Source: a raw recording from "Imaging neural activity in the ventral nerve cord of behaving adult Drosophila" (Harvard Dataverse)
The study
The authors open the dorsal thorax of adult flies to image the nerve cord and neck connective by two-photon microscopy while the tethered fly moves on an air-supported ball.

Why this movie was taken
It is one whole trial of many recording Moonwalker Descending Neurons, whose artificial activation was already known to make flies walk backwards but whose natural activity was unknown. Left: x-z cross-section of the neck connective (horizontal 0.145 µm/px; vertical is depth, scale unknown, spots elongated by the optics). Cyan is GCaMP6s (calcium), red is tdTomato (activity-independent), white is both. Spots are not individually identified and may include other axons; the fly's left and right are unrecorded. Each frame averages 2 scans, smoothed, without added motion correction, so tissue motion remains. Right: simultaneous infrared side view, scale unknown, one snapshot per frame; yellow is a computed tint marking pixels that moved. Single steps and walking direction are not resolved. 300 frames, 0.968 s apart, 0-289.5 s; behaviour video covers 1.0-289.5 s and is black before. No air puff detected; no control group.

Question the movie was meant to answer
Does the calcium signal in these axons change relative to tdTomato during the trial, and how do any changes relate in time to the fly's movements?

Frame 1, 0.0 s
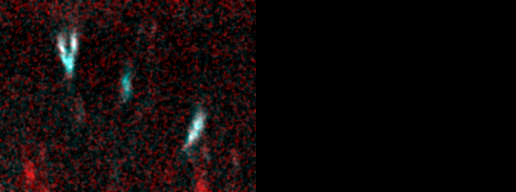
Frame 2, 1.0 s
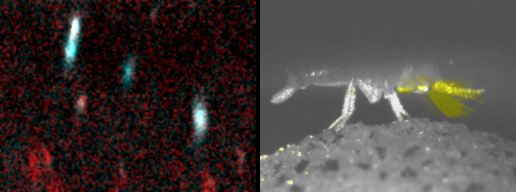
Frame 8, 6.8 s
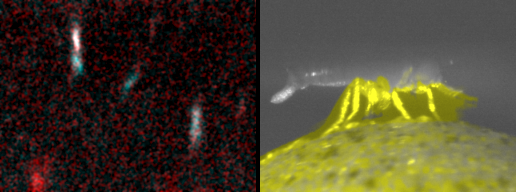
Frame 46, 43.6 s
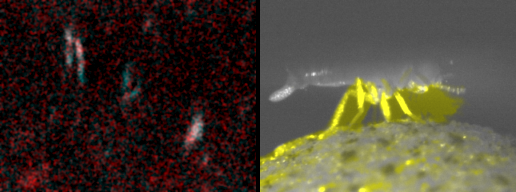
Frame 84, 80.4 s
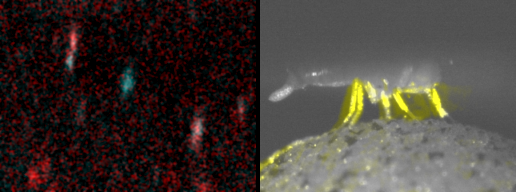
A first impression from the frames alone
Two axons on opposite sides of the connective change calcium almost in lockstep all trial. GCaMP relative to tdTomato rises and falls together in both axons (measured correlation about 0.92), through large states (147-148, 164.6-171, 262-282 s) and lows (141.4, 258.5, 289.5 s), while the central profile does not follow. Shared tissue motion explains this poorly. Inference: a left-right Moonwalker pair driven by a common input, electrical coupling in the brain, or both. Identity is unproven.

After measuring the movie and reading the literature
Left and right backward-walking neurons fire together
Two nerve fibres on opposite sides of a fly's neck, probably the left and right neurons that trigger backward walking, brighten and dim with calcium nearly together over five minutes, as the source paper already reports.

What this movie cannot test comes first. The axons are not traced, gap junctions are not removed, and raw scans were not available for motion correction. Identity and mechanism are therefore inferred; what is seen is a correlation.

Moonwalker Descending Neurons send axons from the brain through the fly's neck and, when artificially activated, make it walk backwards. In 4 of 4 movies, from 3 flies, two bright profiles on opposite sides of the connective rise and fall together in GCaMP relative to tdTomato: 0.925 in this movie, 0.94 in the same fly's second trial, 0.95 and 0.91 in two others. Time-shifted copies reach at most 0.20 here.

Motion explains this poorly. The red signals correlate at only 0.28; regressing out red brightness and position leaves 0.90. Masks drawn from red alone, or fixed boxes, give 0.92-0.93. A central profile between the two, with clear GCaMP, does not follow, although a 20% share of the far axon's modulation would have given 0.51. Its red signal is weak and its identity unknown, so it controls for motion and gain, not for cell type.

Could the processing have made it? Each frame averages two scans with smoothing. Smoothing cannot join spots more than 100 pixels apart. Temporal averaging hides fast differences and can raise r, but averaging two more frames moves it only from 0.92 to 0.94. All 300 frames were used, so it is not a chosen excerpt; clipping is not the cause (0.86 in unsaturated frames).

Several measurements limit the claim. Frame-to-frame changes agree only at 0.38-0.71 across movies and masks. In fly1 1325 one minute-scale window falls to 0.30-0.45, and in fly2 1434 a red-only mask drops to 0.60 in its worst window. In fly2 1434, whole-field GCaMP also follows the pair (0.56-0.62), though removing it leaves 0.84-0.93, and a side profile reaches 0.41 after regression. So 'lockstep' holds for shared slow states, not for fine timing.

The result is already published. The source paper reports left and right MDN correlation of 0.93 in three flies, possibly these same ones, and only 0.53 for the A1 pair. A 2026 preprint shows that synchronous firing of Moonwalker neurons depends on the gap-junction protein Inx8, so electrical coupling is a likely contributor; shared input fits this movie equally well. Nothing biological is left as new.

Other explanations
1. Tissue motion or focus shared by both axons: about 2%. Against: tdTomato r 0.28, residual 0.90, low-motion frames 0.96, central profile flat. For: tdTomato does correlate 0.28-0.56 across movies, so motion adds a little.
2. Display clipping, mask choice or averaging: about 1%. Against: unsaturated frames 0.81-0.93; red-only mask and fixed box both hold.
3. Global GCaMP gain or out-of-focus background: about 3%. Against: central profile flat; whole-field regression leaves 0.84-0.95. For: in fly2 1434 whole-field GCaMP follows the pair at 0.56-0.62.
4. Common synaptic input alone, no electrical coupling: about 20%. It fits this movie equally well; only the published Inx8 work speaks for coupling.
5. Axons of another class labelled by the line: about 5%. Against: the paper identifies left and right MDN axons in this preparation. For: no tracing here.

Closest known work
PMC6197219 (opened): nearest; same line, preparation and result, r = 0.93. Left as new: nothing biological; only my extra controls (red/position regression, low-motion frames, red-only mask, central profile).
PMC13001486 (passages opened): Inx8-dependent synchronous firing of MDNs by voltage imaging after stimulating one cell; differs in being evoked and measured in brain cells. It already carries out the gap-junction removal proposed by the first reader, in another preparation.
PMC7710706 (passages opened): targets downstream of MDN; nothing on left-right MDN correlation in the passages seen.
PMC6097840 (not opened; abstract opening only): larval bilateral MDN pair.

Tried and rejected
- Shared motion: regression and low-motion frames, rejected.
- Mask selected on GCaMP itself: red-only mask and fixed box, rejected.
- Whole-field background: rejected as main cause, though present in fly2 1434.
- Slow drift: high-pass r 0.86 main, 0.72-0.89 others.
- Clipping: unsaturated frames.
- Temporal averaging: averaging two further frames raises r only from 0.92 to 0.94 in the main movie.
- Two independent axons in the rod: upper and lower thirds correlate 0.96 in GCaMP, no separate behaviour at this resolution.
- Movement itself as simple driver: ratio against moving-pixel fraction r = -0.07 and -0.05.
- A lead of one side: not resolvable.

